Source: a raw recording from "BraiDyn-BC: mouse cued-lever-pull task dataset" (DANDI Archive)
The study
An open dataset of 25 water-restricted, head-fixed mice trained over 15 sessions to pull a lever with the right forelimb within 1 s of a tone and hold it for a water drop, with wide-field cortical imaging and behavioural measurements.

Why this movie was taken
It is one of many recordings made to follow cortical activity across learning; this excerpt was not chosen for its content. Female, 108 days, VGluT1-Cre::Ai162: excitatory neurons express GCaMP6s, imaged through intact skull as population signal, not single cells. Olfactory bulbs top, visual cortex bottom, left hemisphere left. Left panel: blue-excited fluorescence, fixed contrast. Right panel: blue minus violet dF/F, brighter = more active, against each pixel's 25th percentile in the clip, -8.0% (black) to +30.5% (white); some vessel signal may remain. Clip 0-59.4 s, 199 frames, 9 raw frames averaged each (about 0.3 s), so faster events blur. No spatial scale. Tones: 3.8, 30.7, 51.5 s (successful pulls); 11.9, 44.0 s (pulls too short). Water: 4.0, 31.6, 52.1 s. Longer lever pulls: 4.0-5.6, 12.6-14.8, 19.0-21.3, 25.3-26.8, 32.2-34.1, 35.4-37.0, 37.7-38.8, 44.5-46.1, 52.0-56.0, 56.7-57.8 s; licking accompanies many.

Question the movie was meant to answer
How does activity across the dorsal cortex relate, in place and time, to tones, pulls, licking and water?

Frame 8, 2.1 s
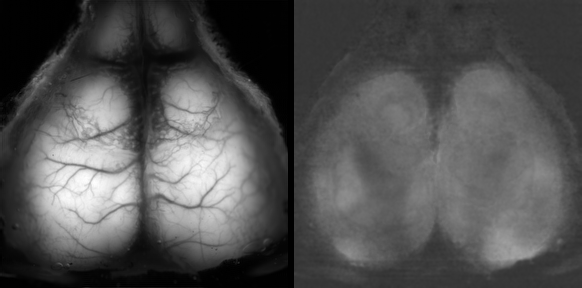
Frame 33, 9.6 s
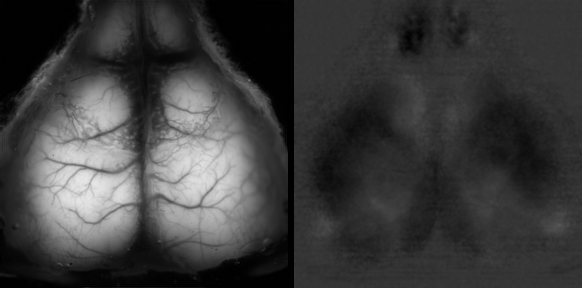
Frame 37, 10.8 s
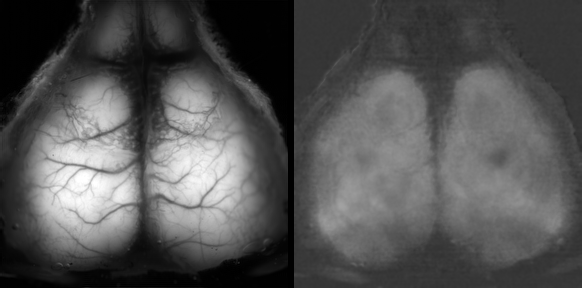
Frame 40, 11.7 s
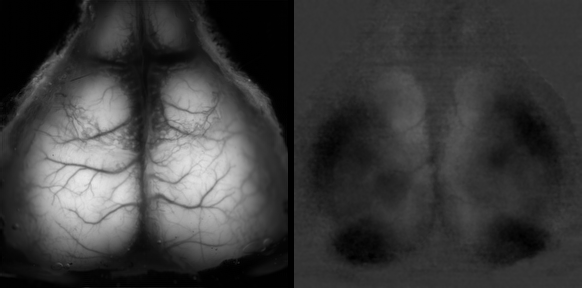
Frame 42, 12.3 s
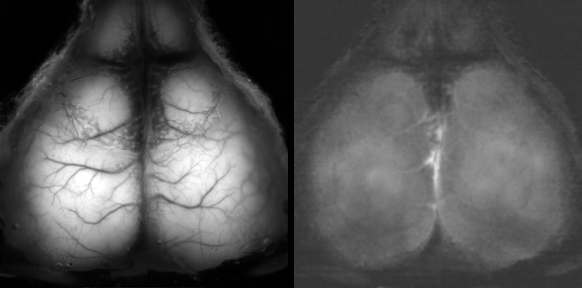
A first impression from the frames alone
Quiet surges are each followed by a licking-and-pulling bout about 1-2 s later, usually across a dip. The notes treat the low-movement surges as spontaneous. Lined up with the event list, all seven (about 2.1, 10.8, 17.1, 23.4, 30.0, 43.5, 50.7 s) precede a lever action: 4.0, 12.1, 19.0, 25.3, 31.6, 44.5, 52.0 s, a lag of roughly 1.0-1.9 s. In most cases activity falls 0.6-0.9 s after the surge peak (frames at 11.7 and, in the left visual cortex only, 44.1 s; notes at 3.0, 18.0, 24.3, 30.6, 51.3 s) before the action-linked rise. Two of the pulls (19.0, 25.3 s) had no tone, so a cue is not needed. Inference: the surge and dip may be an arousal or self-initiation step that opens an action bout, rather than background. Caution: this is post hoc, n = 7, and quiet surges must by definition fall between actions.

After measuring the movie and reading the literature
Quiet cortical surges do not reliably announce lever pulls
In one minute of recording, all seven pauses longer than three seconds between a mouse's action bouts contained a brief cortex-wide surge, but the one-to-two-second lead over the next action largely follows from the task's 3-4 s wait and was not above chance here or in three other recordings.

Seven of seven pauses longer than three seconds between this mouse's action bouts hold a brief, broad cortical surge, 0.65-1.9 s before the next lick or pull. The surges are real: 6-10% in the corrected signal, also present in raw blue light, with negligible motion. Averaging nine frames blurs them but is unlikely to make humps this wide. Their maps are flatter than action maps and hardly resemble them (correlation 0.15). The first reader's list needs trimming: 23.4 s coincides with a lever touch, two peaks are small, and a clear dip follows only five of seven.

The claim that a surge opens an action is not supported. The decisive tests, whole sessions with uncued pulls after long waits and face video, cannot be run here. The test that can be run, sliding brain activity against behaviour, finds no excess of peaks before bouts in this movie (0.57 vs 0.42, p=0.38) or in three of three others. It does find the rise at bout onset, so it works, but seven bouts give little power. On day 11 the same mouse has two surges with the next contact only 3.4 and 4.2 s later, and at rest it makes similar surges for about 40 s without touching anything.

Why does the lag look so regular? The pauses are nearly equal, 3.4-4.0 s. Five of seven next actions follow a tone that the apparatus delivered 3.4-3.9 s after the last pull, as Methods specify. A surge in such a pause must precede action by a second or two, and tight forward and backward lags are the same fact.

Several measurements go the other way. Uniform placement within pauses says surges come late (p=0.016), although this fades to 0.12-0.59 when peaks are also barred nearer to the action. Laying the same pauses over rest recordings, seven of seven is borderline (p=0.059 same mouse, 0.027 another mouse); with stricter peaks, five of seven gives p=0.03-0.21. Background surges alone may therefore not be the whole story. Tone anticipation, a trough after each bout, or weak preparation could add to it; a rebound locked to bout end was not above chance either.

The nearest paper, PMC9671502, reports phase preference before self-initiated pulls and warns that recent pulls impose such structure; PMC10592480 reports strong fluctuations in quiet rest. Nothing new is shown. I favour quiet-state surges inside timer-paced pauses (about 65%). That assignment, and any cause, is inferred from one excerpt of one mouse.

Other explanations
1. Self-initiation or arousal step that opens an action (about 10%). For: 7 of 7 pauses; late placement; rest comparison borderline. Against: shift test p=0.38 here, no excess in 3 of 3 others; same mouse on day 11 has two surges with the next contact 3.4 and 4.2 s later, and six peaks from 35.4 s whose next pull is 6-24 s away, some with licks; rest surges without contact; 5 of 7 actions tone-timed. As a sufficient trigger it is refuted; a weak bias is not.
2. Anticipation of a predictable tone (about 10%). For: tone about 3.5 s after the last pull. Against: uncued 17.1 s. Not testable with 5 tones.
3. Post-bout trough and rebound (about 15%, and it may contribute to the best explanation). For: trough at 0.9-1.2 s after bout end, about -1.3 SD, with a trough in the other task movies; backward lag as tight as forward. Against: a peak 1.6-3.4 s after bout end is not above chance in 4 of 4 movies (0.71 vs 0.54, p=0.36; 0.70, p=0.20; 0.36, p=0.85; 0.11, p=0.98); lag-vs-pause correlations (rho 0.58 forward, 0.39 backward, n=14) do not favour it.
4. Small unlisted face or posture movements (possible contributor, not given a separate share). For: 23.4 s coincides with a lever touch. The load-sensor means cover 2 s, so it is untested.
5. Haemodynamic or imaging artefact (under 5%). Against: seen in raw blue, little motion. Dip depth could be affected by imperfect correction.

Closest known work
Nearest: PMC9671502 (passages opened), wide-field calcium before self-initiated lever pulls. Same: slow cortex-wide activity before pulls, pulls at preferred phases, a decrease beforehand. Differs: no tones, 15 s lockout, many sessions. It warns that oscillations before pulls are likely enforced by repetitive recent pulls, the confound here. What is left as new: nothing shown; only a short description in a tone-cued task.
PMC10592480 (passages opened): strong brain-wide fluctuations in quiet rest that change around locomotion. Same kind of activity; it analyses correlations and variance, not surge timing.
PMC12871110 (passages opened): cortical motion energy correlates with movement 1 s before onset (r about 0.16). Same lead time; uncued, 0.4-4 Hz filtered.
PMC8285666 (passages opened): cue-evoked suppression of orofacial cortex before delayed licking; related to the dip only.
PMC12307678 (opened): source dataset.

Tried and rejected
Artefacts: repeated frames, motion, background, raw vs corrected. Averaging: surges span several 0.3 s frames (half-widths 0.35-1.1 s), so averaging can blur and shift times by about 0.3 s but is unlikely to create them; the corrected panel's baseline is a per-pixel constant and cannot create timing. Excerpting matters: one minute, seven pauses, surges picked after seeing behaviour. Strict rhythm: no clear autocorrelation peak, not claimed. Forward vs backward lag with pause length: inconclusive. My earlier statement that background rate alone accounts for the lag was tested and narrowed. other3 has no qualifying quiet surge, so it tests absence only. Searches: checks.

